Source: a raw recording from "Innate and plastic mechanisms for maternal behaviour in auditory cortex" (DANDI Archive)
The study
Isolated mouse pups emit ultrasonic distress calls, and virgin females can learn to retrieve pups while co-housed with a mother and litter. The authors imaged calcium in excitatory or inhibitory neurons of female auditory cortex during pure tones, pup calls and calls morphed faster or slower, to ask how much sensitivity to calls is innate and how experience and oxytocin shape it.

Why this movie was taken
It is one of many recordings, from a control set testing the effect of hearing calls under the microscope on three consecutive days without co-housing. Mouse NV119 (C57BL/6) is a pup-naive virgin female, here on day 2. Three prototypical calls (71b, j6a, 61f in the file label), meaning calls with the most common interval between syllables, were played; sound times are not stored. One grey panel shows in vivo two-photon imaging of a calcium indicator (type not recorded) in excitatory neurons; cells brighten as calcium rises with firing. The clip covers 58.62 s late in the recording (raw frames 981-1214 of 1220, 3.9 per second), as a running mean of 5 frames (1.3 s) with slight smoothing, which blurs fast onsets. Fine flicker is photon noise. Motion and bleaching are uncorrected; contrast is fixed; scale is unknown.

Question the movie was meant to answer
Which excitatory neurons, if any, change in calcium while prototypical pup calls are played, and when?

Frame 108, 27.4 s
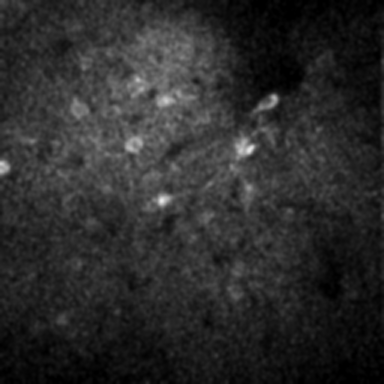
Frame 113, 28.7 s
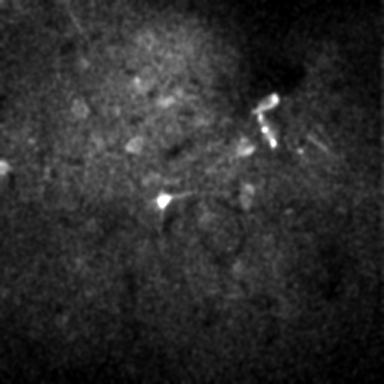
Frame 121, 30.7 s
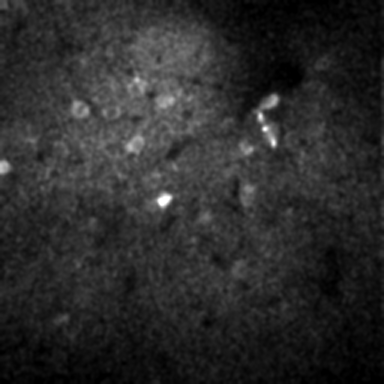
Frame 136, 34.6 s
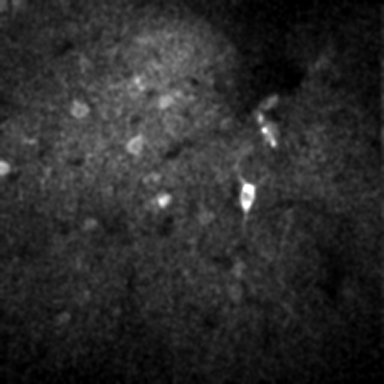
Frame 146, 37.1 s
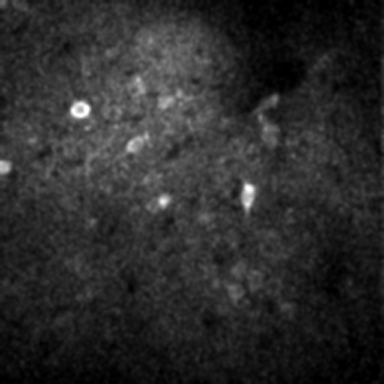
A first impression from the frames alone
The same star-cell, beaded-process and neurite group is active twice, about 23 s apart. Frames: near 27-29 s the star-shaped cell rises first. The beaded process, the neurites to its right and a neurite far away at the upper left then brighten. Near 49-51 s the same four structures brighten again within about two seconds, with the star-shaped cell ahead of the beaded process. The upper-left neurite is far from the others and occupies the same line both times. Membership is not fixed: the teardrop and triangular cells join only the first time and the ring cell only the second, and the upper-left neurite is already bright at 49.7 s, earlier relative to the beaded process. Inference: a recurring assembly, one cell's branches plus a shared input, or a repeated small movement exposing the same fibres. Two occurrences do not exclude chance.

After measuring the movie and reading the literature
Mostly one branching cell, not a repeating group
Four bright structures in a mouse's auditory cortex did light up together twice, but a second recording of the same spot suggests that two of them are probably parts of one neuron and that the other two only sometimes join in, so a repeating cell group is not shown.

The observation is real; the recurring group is not shown. Sound times, a z-stack and the full recording are unavailable, so stimulus locking and membrane continuity are untested, and the four-part pattern failed to repeat in the one movie that could test it.

Near 27-29 s and 49-51 s, all four structures rise: star cell, beaded process, neurites to its right and a distant upper-left neurite. Movement is an unlikely cause. A one-pixel shift accompanies the first episode but not the second, and six steady cells do not brighten consistently, although motion terms do absorb 40% of the bead trace.

The beaded process fires four times in this clip, not two. At 55 s the dot and right neurites rise with it and the star does not. A second recording from the same mouse and day shows the same field (correlation 0.98). There the beaded process fires five times, with no significant star rise in any and the upper-left neurite clear in one. One weak star bump at 29.7 s could be a partial recurrence, but a passing branch of the teardrop cell is as good an account.

Over both clips, the right neurites exceed z 4 in 7 of 9 bead events and the dot in 6 of 9; no right-neurite event occurs alone. Rotating the neurite mask around the bead removes the signal, so spill is not the reason. I infer one neuron crossing the focal plane, at about 80%. Against this, the 33.5 s event gives well under the predicted neurite signal, only 5 of 9 neurite and 3 of 9 dot rises pass individually, and the apparent bridge is no better than some control paths once the bead is removed. The neurites lead the bead in 9 of 9 events by about a frame or less, so a separate input fibre remains possible.

What remains is a twofold coincidence of three units with unstable order. Chosen after looking, the trio gives p = 0.002; any three of twelve gives 0.053 at a 2 s window and nothing unusual at shorter ones. The pair links vanish in the second recording (p 0.54, 0.20), and 5 of 28 unrelated pairs in the main movie also passed, so loose shared activity or a lenient test is plausible.

The clips are about 19% of each recording and averaged over 1.3 s: averaging blurs order, and excerpting could favour a coincidence, but neither makes separated structures co-fire. That pieces of one neuron co-fluctuate and inflate counts is established (PMC12121936), as are auditory ensembles with far more data (PMC6017807). The source paper could not be opened. Nothing new in kind is left.

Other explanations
1. Recurring assembly of separate cells: 6%. For: star-bead and upper-left-bead shifted p 0.005 in the main movie. Against: 0.54 and 0.20 in the same field's second movie; unstable order; post-hoc choice. 2. Right neurites and dot are a different cell, for instance an axon driving the bead cell: about 15%. For: the right neurite half-rise leads the bead in 9 of 9 events, by 0.02-0.29 s, and fails at 33.5 s. Against: leads are at or below about one frame (0.256 s) and inside the 1.3 s average; thin processes can simply rise faster. 3. Shared response to calls or brain state, contributing to the coincidence: about 35%. For: calls were being played; bead events pair 3.4-4.4 s apart (peaks); 5 of 28 other ROI pairs in the main movie also reach p<0.05 (1 of 28 in the second), suggesting loose field-wide co-activity or a lenient test. Against: no significant common period (p 0.068, 0.74). 4. Chance coincidence of sparse units: about 45%. 5. All four are one cell: under 3%; an arc from star to bead is visible at 50 s, but star and bead dissociate in 7 of 9 events. 6. Movement: about 3%. For: a shift at the first episode; 40% of bead variance. Against: none at the second; 1.9 px at 36 s in the other movie gives no bead event. Axial motion not measured. 7. Spill from the bead: rejected by the rotated masks. The percentages for 3 and 4 concern only the star/bead/upper-left coincidence; that for 2 concerns only the bead-neurite unit.

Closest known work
Nearest, opened: PMC12121936, subcellular two-photon toolbox. Same: disconnected ROIs of one neuron co-fluctuate, should be grouped by correlation, checked in a second context, and are overcounted otherwise. Differs: CA3 axons in CA1, grouping threshold about r 0.7-0.8; neurite-dot (0.83, 0.89) meets it, bead-neurite and bead-dot (0.58-0.68) do not. Left as new: nothing in kind, only this instance. PMC6017807 (opened): recurring coordinated ensembles in rat auditory cortex, with spikes, anaesthesia, many events and shuffles. PMC8376248 (opened): stable and transient ensembles in mouse visual cortex. PMC8387235 (opened): related maternal study; no such analysis in passages read. PMC12685297, PMC6664352, PMC6737089: abstracts only; co-tuned auditory ensembles, review of somatic and dendritic calcium signals, auditory avalanches.

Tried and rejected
Common stimulus period: none significant. Motion: not the main cause, though it explains 25% of the right neurite and 18% of the dot in the second movie. Bridge continuity: inconclusive. Spill: rejected. Star bump at 29.7 s in the second movie (about 109 units against 784) coincides with teardrop, bead and upper-left activity, so it could be a weak partial recurrence; I read it as a teardrop branch passing by, since a similar branch lights in the main movie at 38.9 s, not proven. Processing: the 5-frame mean can merge events closer than 1.3 s and makes sub-second order weak, but cannot create co-firing of separated structures absent from others. The 1.1 px smoothing is too small to link them. A single plane hides continuity. Excerpting matters most: each clip is 234 of 1220 frames (19%), so two joint events may be a selection.

